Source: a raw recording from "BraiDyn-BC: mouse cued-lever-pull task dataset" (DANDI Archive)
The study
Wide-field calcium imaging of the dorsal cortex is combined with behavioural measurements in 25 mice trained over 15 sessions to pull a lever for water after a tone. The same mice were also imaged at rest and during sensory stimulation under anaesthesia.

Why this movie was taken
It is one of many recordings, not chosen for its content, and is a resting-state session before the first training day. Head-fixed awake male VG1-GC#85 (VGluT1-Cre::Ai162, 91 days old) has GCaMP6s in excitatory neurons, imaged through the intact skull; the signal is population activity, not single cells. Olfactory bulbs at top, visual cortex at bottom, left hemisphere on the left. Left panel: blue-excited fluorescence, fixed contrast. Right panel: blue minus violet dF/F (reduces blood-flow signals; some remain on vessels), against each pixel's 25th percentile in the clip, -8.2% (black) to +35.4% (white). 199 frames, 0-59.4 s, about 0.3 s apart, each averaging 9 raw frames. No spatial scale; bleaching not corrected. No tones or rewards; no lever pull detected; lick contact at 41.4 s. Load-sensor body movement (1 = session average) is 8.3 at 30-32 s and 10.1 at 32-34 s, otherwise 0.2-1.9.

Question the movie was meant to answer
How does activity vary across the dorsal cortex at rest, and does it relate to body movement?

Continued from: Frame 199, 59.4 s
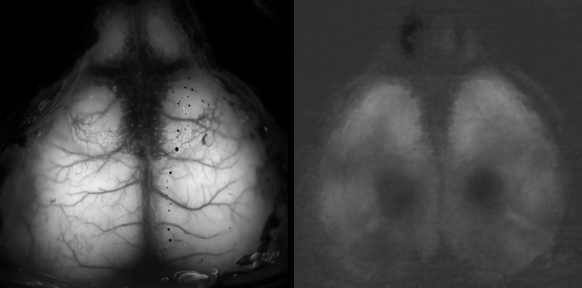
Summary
Excitatory populations across the mouse dorsal cortex, reported by GCaMP6s, move through brief, largely bilateral states that switch within about 0.3-3 s. Shared thalamic, callosal or neuromodulatory drive probably synchronises the hemispheres, while regional circuits shape which areas join and when each falls silent. Broad activation (4.5, 9.6, 25.5, 54.9 s) alternates with widespread lows (8.4, 22.5 s), often through opposed front and back states. Several bursts ended in frontal and anterolateral cortex before parietal and visual cortex (4.8-5.7, 19.2-21.0, 25.5-26.7, 47.4-48.6, 53.1-54.0 s), but the order varied, and frontal islands lasted longest at 18.3 s. During the one large movement, probable limb and trunk somatosensory cortex and visual cortex were strongly active (29.7-33.6 s) and the parietal patches peaked again at 34.8-35.1 and 36.3 s. The persistent frontal low during that bout appears mainly after blood-flow correction, so it is uncertain; the frontal lows at 21.3, 26.7 and 54.3 s are equally deep without correction.

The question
Resting activity varies strongly by region and moment, as bilateral but shifting patterns: frontal islands at 18.3 s, parietal and visual activity at 29.7 s, a one-sided parietal focus at 52.5 s, and frontal-lateral activity at 59.4 s. Movement relates to some of these patterns and not others. The large bout (30-34 s) accompanies strong parietal and visual activity. Outside 30-38 s, all seven 2-s periods with movement at or above the session average also contain raised right parietal (peaks 9-16%, against a median of 3% in the other 18 periods) and right olfactory bulb activity (12-26% against 6%), while frontal peaks do not differ. This mouse's session the next day shows the same parietal and bulb rise with movement. Frontal and lateral bursts, such as those at 15.9, 41.1 and 44.1 s, occur without detected body movement. Seven small events chosen after the fact, with 2-s averages and no whisking or breathing record, cannot show which comes first.

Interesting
1. The olfactory bulbs brighten and dim partly independently of frontal cortex: bright beside low frontal cortex at 21.0 s, nearly flat through the frontal burst at 15.9 s, and below reference at 52.5 s. They rise with parietal and posterior cortex when the mouse moves slightly. Sniffing may drive them; in other work awake bulb output activity follows sniff timing (PMC3610170). Outside the bout the implied violet signal barely changes there, so blood flow is an unlikely cause. Record respiration to test it.

2. Frontal cortex often falls first, sometimes reigniting within about one sample (54.6-54.9 s), and some bursts halve in the next. These jumps are as large before blood-flow correction. Adaptation, inhibition or withdrawn thalamic drive could explain them, but brief, bilateral, anterolateral events above 10% also resemble the epileptiform activity of some GCaMP6 lines (PMC5604087). Electrophysiology at full frame rate would separate these.

3. Rounded parietal patches, probably hindlimb or trunk somatosensory cortex, are active around movement but left out of frontal-lateral bursts at 15.0, 18.9, 44.1 and 59.4 s. Weak body feedback or local inhibition might gate them. I am fairly sure of the exclusion, less of the identity. Map them by hindlimb and trunk stimulation, film posture, and silence thalamic input.

